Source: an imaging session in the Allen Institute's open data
# A putative interneuron in motor cortex earns water, and a small ensemble comes with it

In this session a mouse's water supply was handed to one neuron in upper layer 2/3 of motor cortex, a cell the experimenter believed to be inhibitory. The cell turned out to have two very different sets of associates. One set appeared to drive it: light aimed at excitatory neurons activated it at 11 of 37 sites tested. The other set fired with it: 19 cells shared its bursts, and had done so before the task began. The presumed drivers were nearly uncorrelated with it during behaviour.

The mouse therefore seems to have worked the task through an existing ensemble, with the rewarded cell's own bursts growing modestly. Everything measured here comes from one session in one mouse, and the cell's inhibitory identity is an inference.

## The circuit and the experiment

Excitatory neurons in layer 2/3 connect sparsely to each other and densely to nearby inhibitory neurons. In slices of mouse visual cortex, an excitatory cell contacts about 6% of its excitatory neighbours within 100 µm, but 46% of the fast-spiking interneurons (Hage et al., 2022, eLife). In the living animal, stimulating one pyramidal cell can recruit about 30% of nearby somatostatin interneurons (Kwan and Dan, 2012, as reviewed by Yavorska and Wehr, 2016, Frontiers in Neural Circuits). An interneuron thus pools the activity around it, which might make it hard for an animal to control on its own.

The mouse was a head-fixed, eight-month-old female. Two-photon calcium imaging followed 749 cells and the rewarded, or conditioned, neuron at 58 frames per second, 140 µm below the surface of primary motor cortex. A virus supplied a calcium indicator to neurons of all types. A transgene put the light-gated channel ChRmine into glutamatergic cells, so inhibitory cells should be visible but not directly excitable by light. Activity is given below as a percentage rise over baseline fluorescence. The conditioned neuron's signal was saved for only half the frames and includes background light, so its percentages are only roughly comparable with the others.

Each trial began with a tone and a water port out of reach. The conditioned neuron's fluorescence stepped the port closer, with a delay of about half a second. Arrival within 10 s earned water at the next lick. The mouse succeeded on 100 of 107 completed trials in 18.6 minutes. In the standard form of this task, mice raise the chosen cell's activity within tens of trials while most other cells change little (Daie et al., 2026, bioRxiv preprint).

A 2.5-minute rest period preceded the task. Before and after the task, a laser stimulated 51 sites, one at a time, each centred on a presumed excitatory neuron. The conditioned neuron can be followed only in the second of these blocks. So can four cells that the experimenter began monitoring along with it, presumably as other candidate interneurons.

## Many local sites drive the conditioned neuron

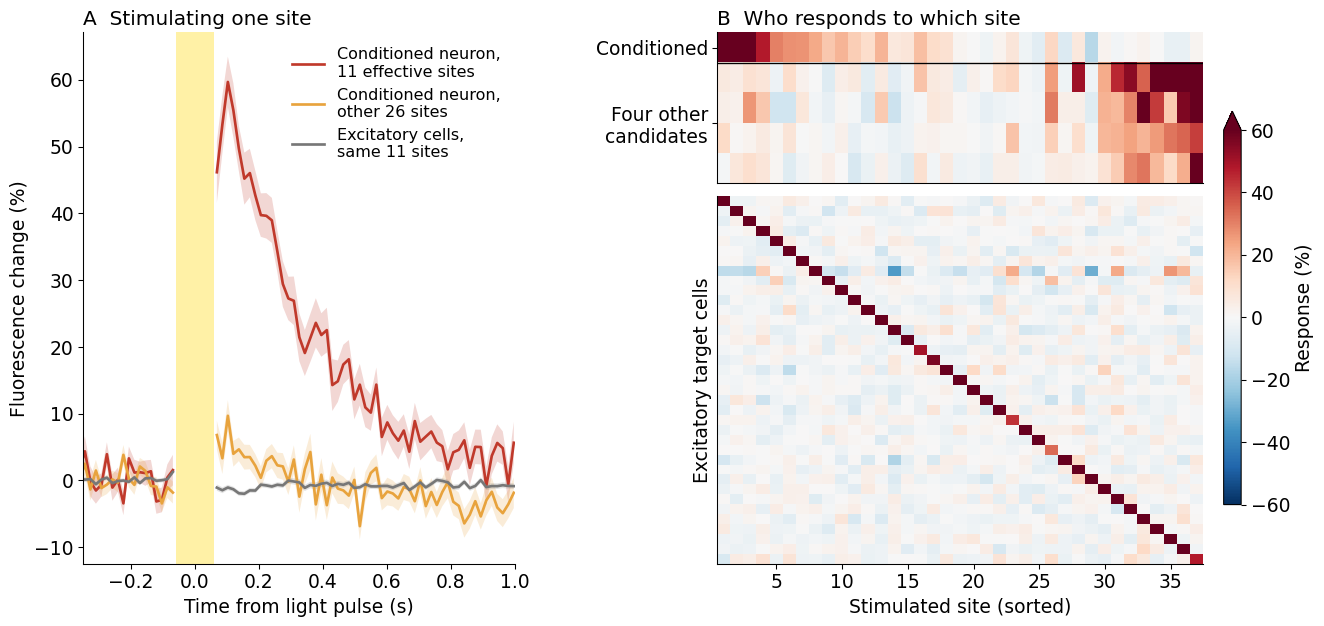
Thirty-seven sites had a clearly responding target cell and enough clean repeats, typically 14. A light pulse roughly doubled the target's fluorescence. It did almost nothing to the other targets: only 5 of 1,332 possible pairings showed excitation at p < 0.01, about the number expected by chance.

The conditioned neuron responded to 11 of the 37 sites, or 30%, by the same criterion (panel A). Its responses ranged from 18% to 101%, with a median of 28%. The strongest site therefore evoked a signal as large as a big natural burst. Responses peaked about 0.1 s after the pulse and decayed with a time constant of 0.28 s.

These inputs held steady over 28 minutes of stimulation. The pattern across sites repeated between the first and second halves (correlation 0.89), and the mean response over all sites was 14% and then 15%. The targets themselves were less durable. Their direct responses roughly halved between the start of the first block and the end of the second, and about a fifth grew lastingly brighter, possibly from light damage.

Such convergence supports the experimenter's label. A somatostatin cell is the best guess, because excitatory synapses onto those cells are known to strengthen during a burst, allowing one presynaptic neuron to make them fire. No marker confirms this.

Nor are the 11 sites proven single synaptic connections. The response outlasted the light and was absent from the excitatory cells, so it was not stray light. But it was larger at sites that produced a brighter flash (rank correlation 0.61), and it followed the target's own pulse-to-pulse variation only weakly (0.14). Pulses with no identifiable target response also activated the cell, by 28% on average. Some sites probably recruited unmonitored neighbours, so the targets are only its presumed drivers.

## Cells with different local inputs still fire together

The four other candidates were also widely driven, by 5 to 11 sites each (panel B above). They all preferred much the same sites, with input patterns that correlated at 0.77 to 0.93. The conditioned neuron preferred different ones, and its pattern correlated with theirs at −0.11 to −0.25. The simplest guess is that the four lie close together and the conditioned neuron lies elsewhere, each sampling its own neighbourhood. Cell positions were not available to check this.

During the task that division narrowed greatly. The four correlated with each other at 0.33 to 0.48, and with the conditioned neuron at 0.27 to 0.45. Allowing for their noisier signals, the averages were 0.57 and 0.46. Cells with quite different mapped inputs thus fired together, though somewhat less closely than cells that shared them.

The 11 presumed drivers also said almost nothing about when the conditioned neuron would fire. Their median correlation with it in the task was −0.04, against 0.03 for ineffective targets (panel D below). In a far larger sample, Daie and colleagues found a positive relation between correlation and causal influence, but one too weak for 37 sites to detect.

Eleven cells are a tiny share of any neuron's inputs, and an artificial burst may be much more effective than ordinary firing. Still, the results suggest that a widely shared signal sets much of the timing of these cells. It could be a broad rise in excitation that reaches every neighbourhood, or a long-range or neuromodulatory input.

## The cell belonged to an ensemble before it was rewarded

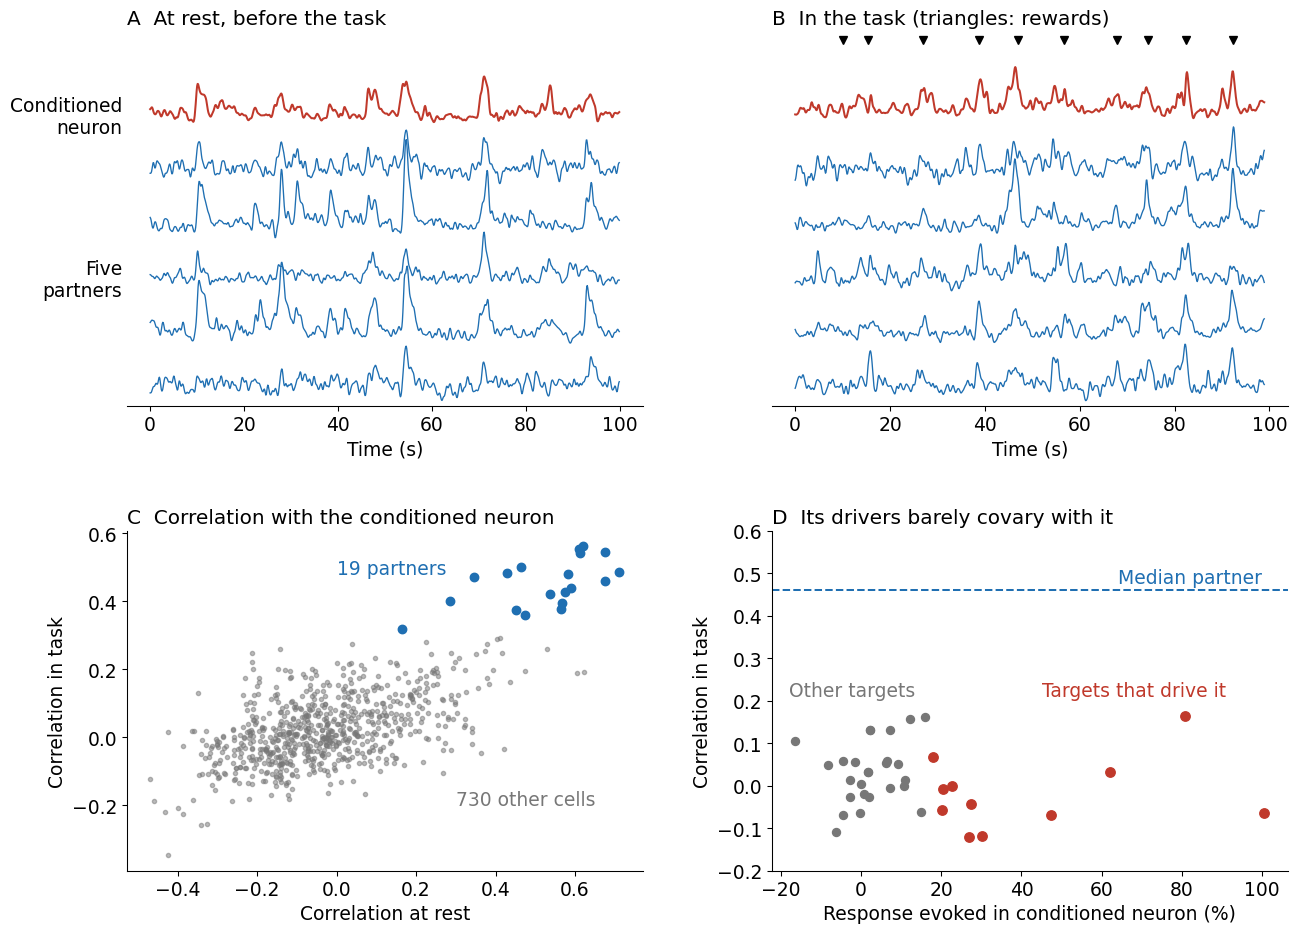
The typical imaged cell was unrelated to the conditioned neuron, with a median correlation of 0.02. Nineteen cells, 2.5% of the population, exceeded 0.3 and had a median of 0.46. These are its partners, the top of a continuous range. With the recordings shifted against each other in time, no cell ever exceeded 0.2.

The task did not create this group. At rest the partners burst together nine times in 2.5 minutes, and their median correlation with the conditioned neuron was 0.57, against −0.05 for other cells (panels A to C). The partners were identified from the task alone, so the rest period is an independent test.

The 19 best-matched cells predicted 54% of the conditioned neuron's variance in held-out stretches of the task. All 749 cells together did hardly better, at 56%, and without the partners they managed 39%. Nineteen random cells predicted 9%, and the timing of tones, rewards and licks predicted 21%.

Optical contamination is an unlikely explanation. The partners shared no appreciable frame-by-frame imaging noise with the conditioned neuron, as pieces of the same cell would. Their median correlation remained 0.30 after allowing for task events and for fluctuations in the surrounding tissue, which also reflect brain motion.

Two of the four other candidates were partners, and the remaining two ranked 21st and 38th of 749. All five cells shown to have convergent input thus sat in or beside this group. The partners may be a network of interneurons of one class. Somatostatin cells are known to be electrically coupled, highly synchronous and strongly excited by acetylcholine (Yavorska and Wehr, 2016), and any of these properties could bind such a group. For the 17 partners whose inputs were not tested, that identity is a guess.

## The ensemble rides a broad wave before reward

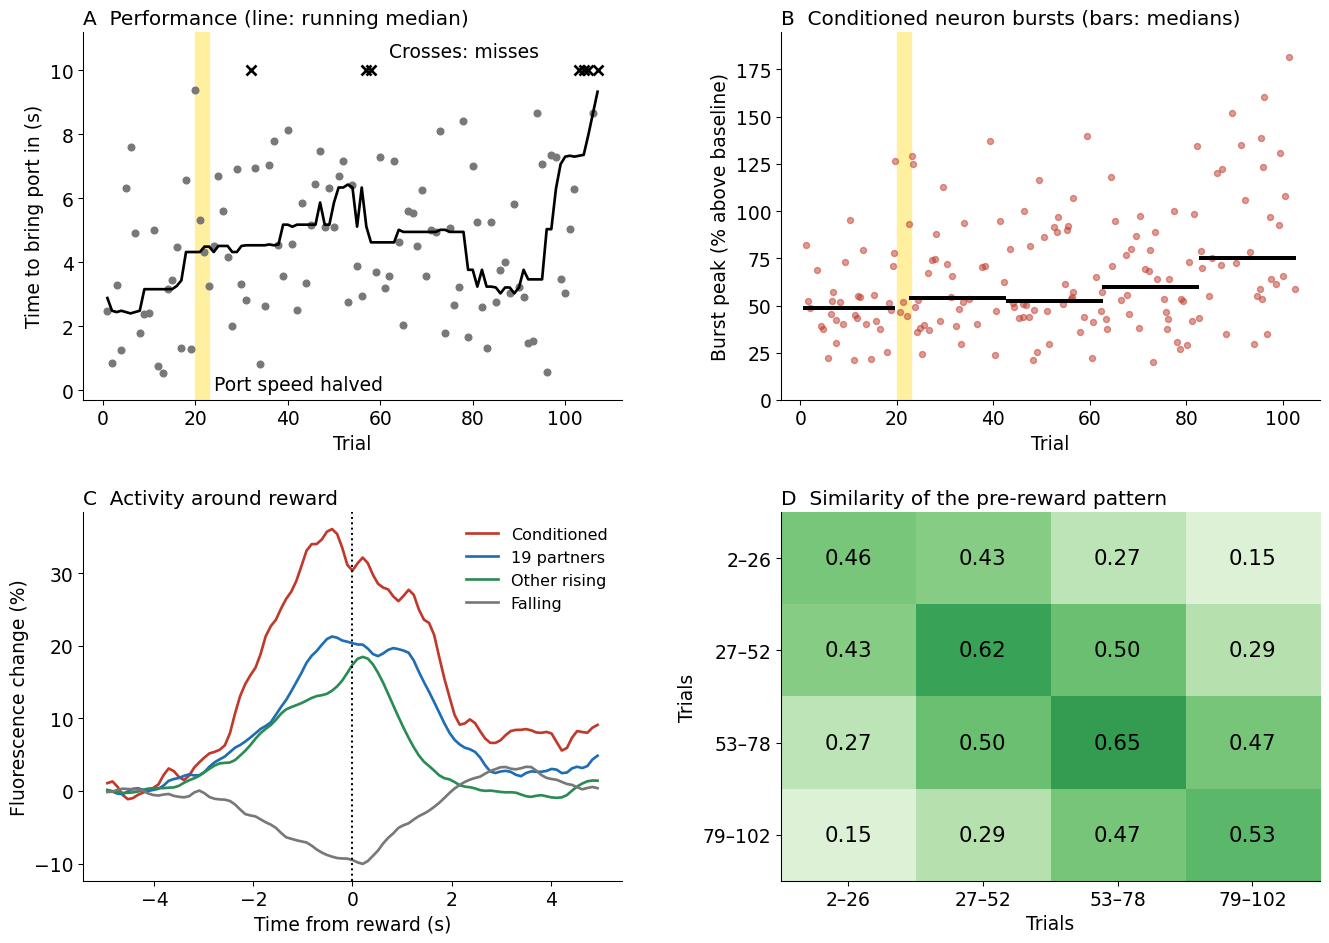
The tone was a weak stimulus for this circuit. It excited 39 cells (5%), and the conditioned neuron's response was small and unreliable. The main event came seconds later, at a variable time. In the last 1.5 s before reward, 228 cells (30%) were more active than before the trial and 40 (5%) were less active, each at p < 0.01. The rising cells included 18 of the 19 partners (panel C).

The conditioned neuron reached half its peak 1.9 s before reward and peaked 0.4 s before it. That rise is guaranteed, since the cell moves the port. The other cells had no such obligation. Their rise began before the tongue met the port, since fewer than one rewarded trial in ten had a contact more than half a second before arrival. Licks into the air went unrecorded, however, and the mouse was clearly ready, licking a median of 76 ms after arrival.

From moment to moment, the 210 rising cells outside the ensemble led the conditioned neuron by 0.3 to 0.5 s, in every quarter of the session. The partners had no measurable lead or lag. After reward the broad population fell to half its peak in 1.0 s, whereas the conditioned neuron and its partners took 1.8 s.

This order fits feedback inhibition, in which excitatory activity builds, interneurons accumulate it, and their firing outlasts it. Slow calcium clearance is an unlikely cause, since the cell's light-evoked signal decayed faster than the targets' (0.28 against 0.37 s). The evidence is still only suggestive: the correlation is modest, about 0.3, and in reward-aligned averages the wave peaks 0.6 s after the cell. The wave itself probably accompanies a movement or the touch of the approaching port.

Half the population, 375 cells, showed no reliable change at the tone, before reward or after it. Most were not silent: 274 had the sharp, intermittent signals typical of firing neurons. They may serve movements that this task did not time.

## Bursts grew late, but performance improved little

The mouse won all of the first 19 trials, bringing the port in after a median of 2.5 s. Around trial 20 the rule was made harder, so that the same activity moved the port about half as fast. From trial 59 the water valve also stayed open a quarter longer. Median times in blocks of 20 trials under the harder rule were 4.5, 5.5, 5.0 and 3.6 s (panel A above). The recovery looks like learning, but the trend was not reliable (p = 0.29).

The neuron changed more clearly than the behaviour. Its median burst grew from 50% in the first 19 trials to 76% in trials 83 to 102 (panel B). Bursts became no more frequent, at 11 and then 9 per minute, and the baseline between them stayed level. Growth under the harder rule (p = 0.03) rested on those last 20 trials, with no trend over the preceding 60. By a rough estimate, the cell's early activity would have met that rule after 5.0 s and its late activity after 4.1 s.

Over the same span, its activity just before the port arrived rose from 29% to 56%. The partners went from 29% to 33%, and the population average did not change. No more than 2% of cells had a more consistent upward trend. Part of this apparent selectivity is built in, because a harder rule demands a larger burst before each success. Counting only trials under the harder rule, 125 cells matched or beat it.

The conditioned neuron never broke away from its ensemble. Its correlation with the partners' average was 0.77 at rest, dipped to 0.55 in the first trials and recovered to 0.79. From that dip, its response to a given amount of partner activity doubled, ending at about 1.4 times the resting value. The median partner's response to the rest of the group grew 1.3-fold over the task, though three partners also doubled.

One reading is that reward amplified the cell's share of an existing signal, through stronger excitatory input or release from inhibition. A more vigorous movement that happened to favour this cell would look the same. Without an input map from before the task, synaptic change cannot be shown.

## The surrounding pattern changed while its size held

The pre-reward wave stayed about the same size, but different cells carried it as the session went on (panel D above). Among the 730 cells outside the ensemble, patterns from alternate trials within one quarter of the session correlated at 0.46 to 0.65. The first and last quarters correlated at only 0.15. With trial order shuffled, that value was typically 0.50 and never fell below 0.30.

Between those quarters, 29 cells gained pre-reward activity and 29 lost it, where chance would give about seven changes in all. Drifting focus is unlikely to be the whole cause. Among cells whose baseline brightness changed least relative to the field, the first and last quarters still correlated at only 0.18.

An interneuron that pools many inputs could explain how the rewarded signal survived this turnover, since many different excitatory patterns would activate it. Rewarding such a cell may leave the animal free to vary what it does. This is a guess, and the turnover could reflect changing posture, effort or thirst without any plasticity.

## At the end ensemble and wave fell quiet, with two eruptions

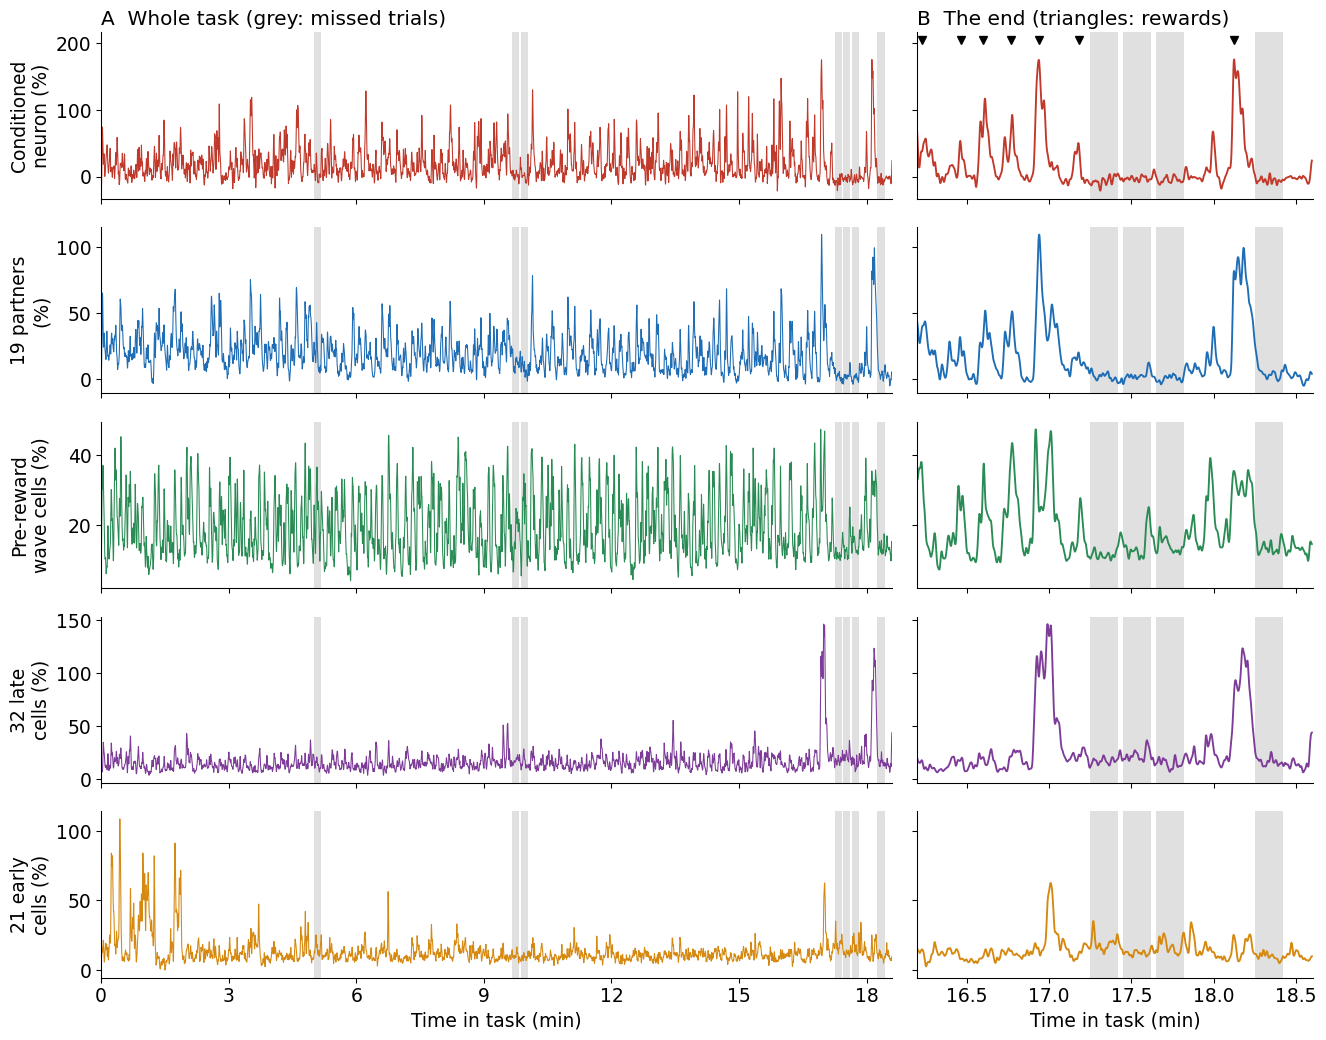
The mouse missed four of the last five completed trials. During these failures the conditioned neuron's mean level dropped from 25% to about zero, and the partners dropped from 19% to 4%. The broad wave faded with them: its cells spent about 70% less time strongly active. The remaining two-thirds of the population carried on undiminished. The task-related network as a whole had subsided, as if the mouse had stopped trying. The ensemble also fell quiet during two consecutive misses in mid-session.

The cell had not been lost or exhausted, because its two largest bursts of the task came in this period, at 183% and 192%. One came shortly before the failures and one in the midst of them. Each belonged to a population event lasting almost 7 s. Some 50 cells were strongly active both times, among them many partners and 32 late cells that otherwise did comparatively little.

The two events resembled each other (pattern correlation 0.72) far more than they resembled ordinary task bursts (about 0.2). The second could not have served to move the port, which had already been waiting within reach for 7 s. The mouse resumed licking about half a second after it began.

Another 21 cells marked the opening of the task. They fired in long bouts during the first two minutes, stayed largely quiet for the next 15, and reappeared briefly in the tail of the first large event. They hardly overlapped with the partners or the late cells.

A sated or drowsy animal that twice roused itself with a large movement would produce this ending. The early cells might likewise reflect grooming or settling in. Whatever the behaviours were, the ensemble joined resting bursts, rewarded bursts and these rare eruptions alike. It looks like a general indicator of action or arousal that the task put to use.

## What remains open

No pupil, eye, whisker or limb measurements were available, so movement and arousal remain the leading rivals to any account based on direct control of the cell. The mouse's earlier training is also unknown. The five candidate cells were hand-picked, probably for responding to stimulation, so their input counts do not describe interneurons in general.

The firmest results are that the rewarded cell received strong, stable, convergent local drive, and that its natural bursts were shared with a small ensemble that existed before the task. Cell-type markers, a record of body movement and input maps from both sides of the task would show whether reward changed this cell's synapses or only how the mouse recruited its ensemble.

